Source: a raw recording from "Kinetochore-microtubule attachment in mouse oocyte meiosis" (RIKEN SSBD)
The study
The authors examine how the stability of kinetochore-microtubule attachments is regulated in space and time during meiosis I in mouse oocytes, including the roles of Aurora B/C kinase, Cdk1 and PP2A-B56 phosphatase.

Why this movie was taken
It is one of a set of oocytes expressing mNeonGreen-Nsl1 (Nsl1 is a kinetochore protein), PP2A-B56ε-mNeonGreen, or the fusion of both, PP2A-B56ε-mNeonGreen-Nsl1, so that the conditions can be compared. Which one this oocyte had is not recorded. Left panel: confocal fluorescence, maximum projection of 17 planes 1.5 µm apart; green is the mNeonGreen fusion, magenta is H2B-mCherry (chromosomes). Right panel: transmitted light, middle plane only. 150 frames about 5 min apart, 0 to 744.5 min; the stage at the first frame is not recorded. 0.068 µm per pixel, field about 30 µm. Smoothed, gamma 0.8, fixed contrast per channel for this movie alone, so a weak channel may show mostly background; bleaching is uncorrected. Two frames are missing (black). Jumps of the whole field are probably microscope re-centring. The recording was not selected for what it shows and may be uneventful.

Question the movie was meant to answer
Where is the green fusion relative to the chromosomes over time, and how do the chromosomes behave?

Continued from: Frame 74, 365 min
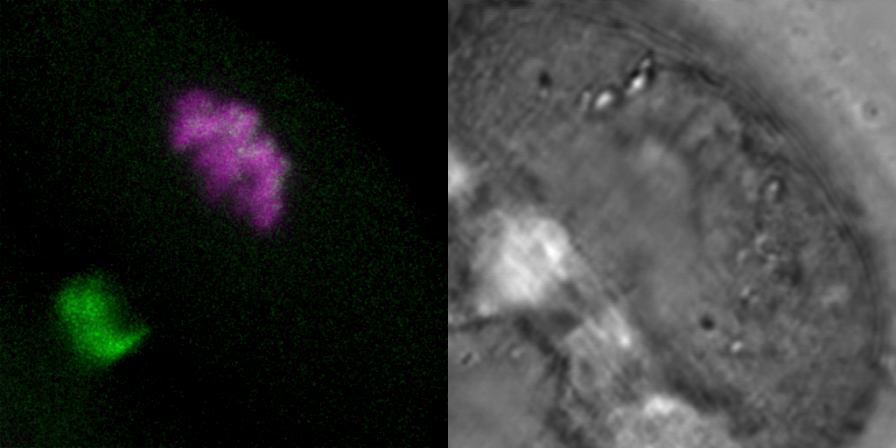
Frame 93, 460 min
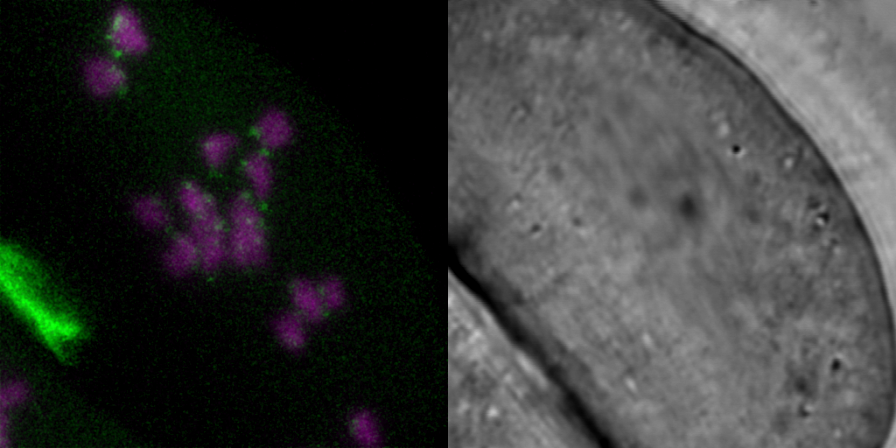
The cell has left anaphase I and gone straight into a second meiotic M phase. Its chromosomes stay merged until 380 min, loosen by 395 min and stand apart as condensed bodies by 410 min. mNeonGreen foci reappear, often paired, as expected if kinetochores reload the fusion while Cdk1 activity returns. The other cell's set, briefly visible, does likewise.

The chromosomes then scatter from about 12 to 24 µm by 430 min and at least 30 µm by 460 min, regrouping into a central cluster and outliers. Prometaphase pushing could start this. Faint parallel streaks appear among them in transmitted light from about 440 min, so some spindle fibres are probably forming, but the continued spread suggests a disorganised meiosis II spindle. No plate forms.

The midzone fusion stays about 5 µm long until 390 min, then broadens to 8–9 µm by 410 min and roughly doubles in total signal as the kinetochores reload, before flattening along the cell boundary. My expectation of continued midbody compaction was wrong; it may be a persistent remnant that gains fusion, although a depth change could add to the brightening. The cell also deepens from about 16 to 24 µm, so the polar body is unusually large or division was nearly equal. Neither abscission nor the construct is resolved.

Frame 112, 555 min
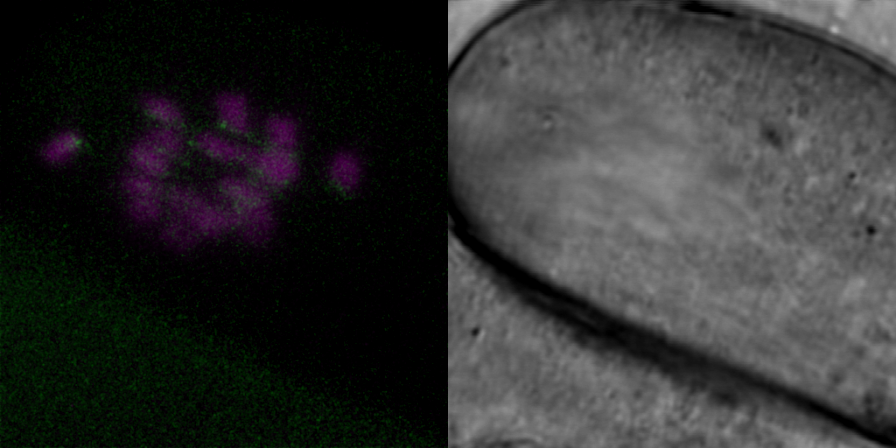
The chromosomes of the followed cell, probably the polar body, are being gathered back together on what now looks more like a meiosis II spindle. They remain scattered through 490 min, form two loose groups by 510 min, then converge over 540–555 min into a cluster about 11 by 10 µm. Streaks in the granule-poor zone become clearer from 525 min and run through this region, suggesting microtubule bundles. mNeonGreen foci partly line a small central gap, resembling an early prometaphase arrangement. Two chromosomes remain outside at opposite ends, with foci facing inward, so congression is incomplete and no tight plate exists. The neighbouring cell's set, in view at 475–500 min, is better gathered, as a rosette of separate chromosomes.

The bright midzone remnant thins and then disappears between 465 and 470 min, while its site is still in view. Two parallel membranes now border that contact. The midbody probably disassembled or was cut, making abscission more likely, but it could have left the imaged depth. H2B-mCherry and kinetochore foci both dim, perhaps from bleaching or depth, so fusion loss from kinetochores cannot be inferred.

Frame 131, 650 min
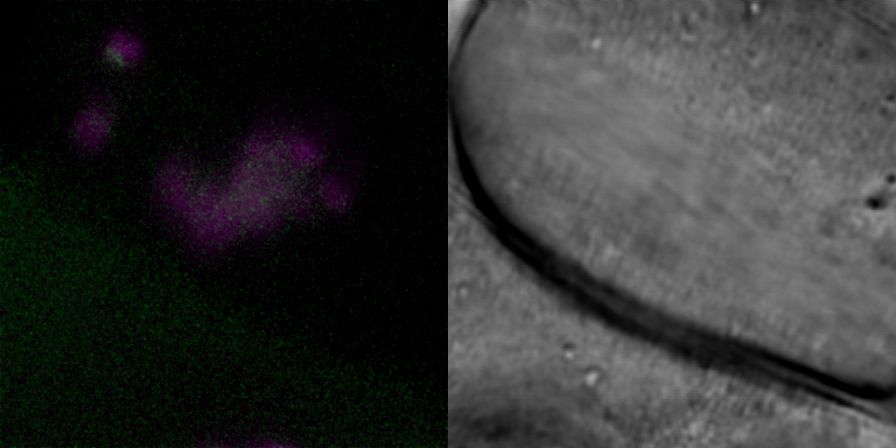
The followed cell's chromosomes fail to settle into a stable meiosis II plate, even though the spindle-like streaks persist. The right-hand outlier joins the cluster by 570 min, but the set loosens by 585 min and several chromosomes sit apart by 600 min. By 635–650 min most form a bent band about 10–12 µm long, with its main arm across the streaks, so partial alignment is likely.

Congression is also reversing for some. A chromosome at the cluster's edge at 620 min lies well away by 635 min, near the persistent outlier on the side where a pole would be expected. The outlier's mNeonGreen focus no longer points steadily at the cluster. Unstable or one-sided attachments probably explain this.

The main mass blurs while the outlier keeps a clear focus, so depth is likelier than decondensation or kinetochore loss. No anaphase II is seen. Cytoplasmic fusion stays higher in the neighbouring cell, consistent with separated cytoplasms but not proof of abscission.

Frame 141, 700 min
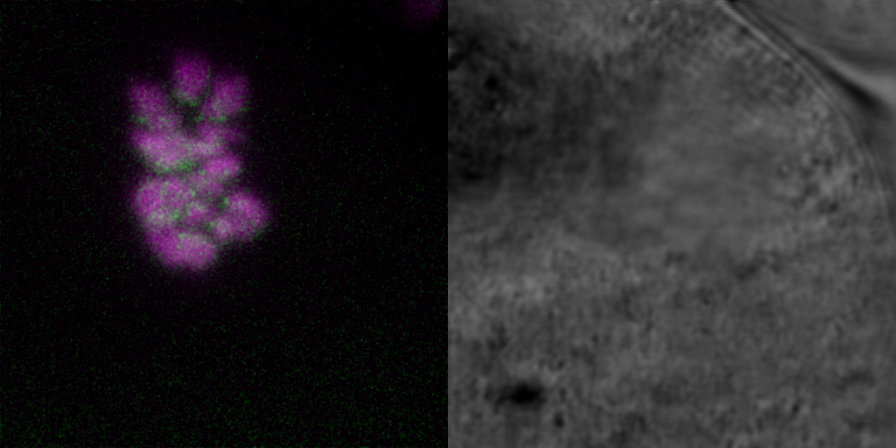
The two products of meiosis I are still in M phase II, and neither has separated its sister chromatids. In the cell followed so far, alignment keeps deteriorating: the tip of the bent band comes away from 655 min and joins the two outliers in a line toward the presumed pole, while fainter chromatin loosens on the far side by 680–690 min. Loss on both sides suggests unstable or one-sided attachments, though the cause is unresolved.

Re-centring then brings the neighbouring cell's set fully into view. This set is better gathered, an irregular band about 15 by 9 µm; a chromosome at its edge has moved in by roughly 3 µm since 690 min. mNeonGreen foci lie mostly in the interior and chromosome arms point outward, as in a compact prometaphase or a tilted, imperfect plate.

These crisp chromosomes and foci, beside the other set's blur at 690 min, strengthen depth as the cause of its blur. Its faintness could also reflect bleaching, because the neighbouring set spent long periods outside the field. The construct remains unknown.

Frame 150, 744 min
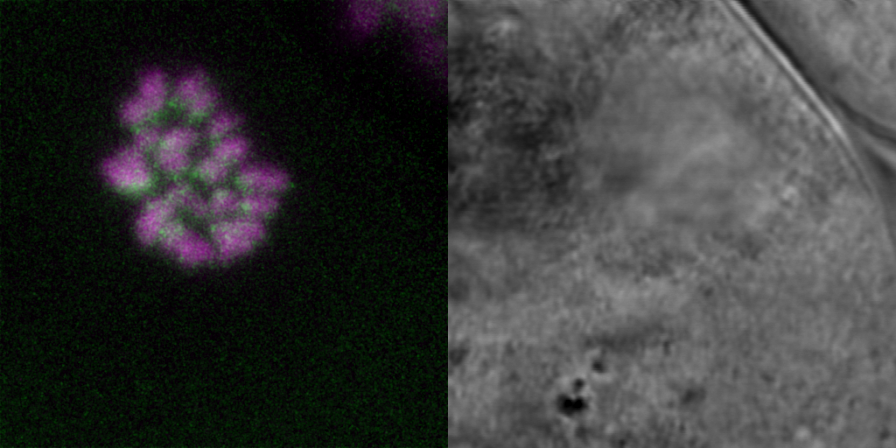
The neighbouring cell remains in M phase II, and its chromosomes now form a round, looser rosette instead of an elongated band. The two-lobed band holds until about 720 min, then broadens quickly by 730 min, changing overall from about 15 by 9.5 to 14 by 12.5 µm. By 740 min gaps open inside it. The mNeonGreen foci line these gaps while the H2B-mCherry arms point outward. A plate tilting face-on as its spindle rotates would produce this view. Bodies also shift relative to their neighbours, however, so real loosening or regrouping probably contributes.

Fainter chromosomes of the first cell come into view across the boundary. Because the boundary itself barely moves, that set has probably spread or shifted toward the contact, unless depth has changed.

The recording ends without visible sister separation, more than five hours after individual chromosomes reappeared. That fits the usual metaphase II arrest, although alignment is imperfect. The earlier midzone signal still favours a B56ε-containing fusion, without distinguishing the two possibilities.

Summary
The oocyte leaves prophase arrest as its nuclear envelope breaks down at about 20–25 min, and its chromosomes condense into bivalents. By 55–100 min, kinetochores face the inside of an expanding chromosome belt, probably because an early spindle pushes arms outward. From about 145 min the belt collapses toward the spindle middle. Bivalents then stretch asynchronously, with opposite kinetochores 4–5 µm apart by 200 min, which indicates probable biorientation before congression is complete.

An uneven plate forms by 310 min. Homologues separate by 325 min, presumably after separase cleaves arm cohesin, even though one bivalent never fully aligned. The fusion gathers at the midzone by 335 min, and cytokinesis compacts it by 360 min. Abscission was never proven.

Both chromosome sets reappear as condensed individual chromosomes around 410 min. The set in the probable polar body scatters, regroups near 555 min, then loses alignment. The neighbouring set stays better gathered. Neither visibly separates sister chromatids by 744 min.

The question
The movie answers this partly. The fusion marks clustered centromeres at 5–15 min and briefly overlaps all chromatin at 20–30 min. It then sits at kinetochores: on the belt's inner edges at 100 min and at the tips of stretched bivalents at 200 min. Its foci brighten about 1.5–1.6-fold between 100 and 210 min and stay bright until anaphase. They then dim to less than half by 345 min while much of the fusion moves to the midzone (335–365 min). Foci return by 410 min, as the midzone remnant brightens again before vanishing at 465–470 min, and foci remain at 744 min, although bleaching and depth limit later comparisons.

Chromosomes form a belt, biorient unevenly, segregate and re-enter M phase. Midzone signal favours a B56ε-containing fusion: of three other oocytes in the set, one with strong kinetochore foci had no midzone band, and one had a strong midzone signal. That midzone-positive oocyte lacked the centromere foci seen here before envelope breakdown, so the two signals together lean toward B56ε-Nsl1. The construct, attachment stability and its effect cannot be established from one oocyte.

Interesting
1. Anaphase begins about 5 h after envelope breakdown with one bivalent unaligned (310–325 min). Three other oocytes in the set, of unknown construct, took about 6.7–7.5 h. Early checkpoint silencing by stabilised attachments is possible. Confidence is high in the misalignment and early timing, low in the cause. Test with Mad2 imaging, cold-stable microtubule assays and matched control oocytes.

2. The fusion concentrates at the midzone while kinetochores dim (325–365 min). It may bind midzone proteins such as KIF4A, which PP2A-B56 binds in somatic cells (PMC12357305), perhaps bringing phosphatase there. Confidence is high in the accumulation, low in its function. Compare all three constructs, use a B56 mutant unable to bind its motif partners, and photobleach or photoconvert the fusion to test transfer.

3. Both division products keep condensed chromosomes, and the polar body seems unusually large, or division nearly equal. Shared cytoplasm or sufficient inherited Cdk1 activity could sustain M phase in both. Confidence is moderate, because the small field hides full cell sizes. Image whole oocytes with membrane and tubulin markers, test dye exchange between the products, and measure cyclin B and Cdk1 activity in each.

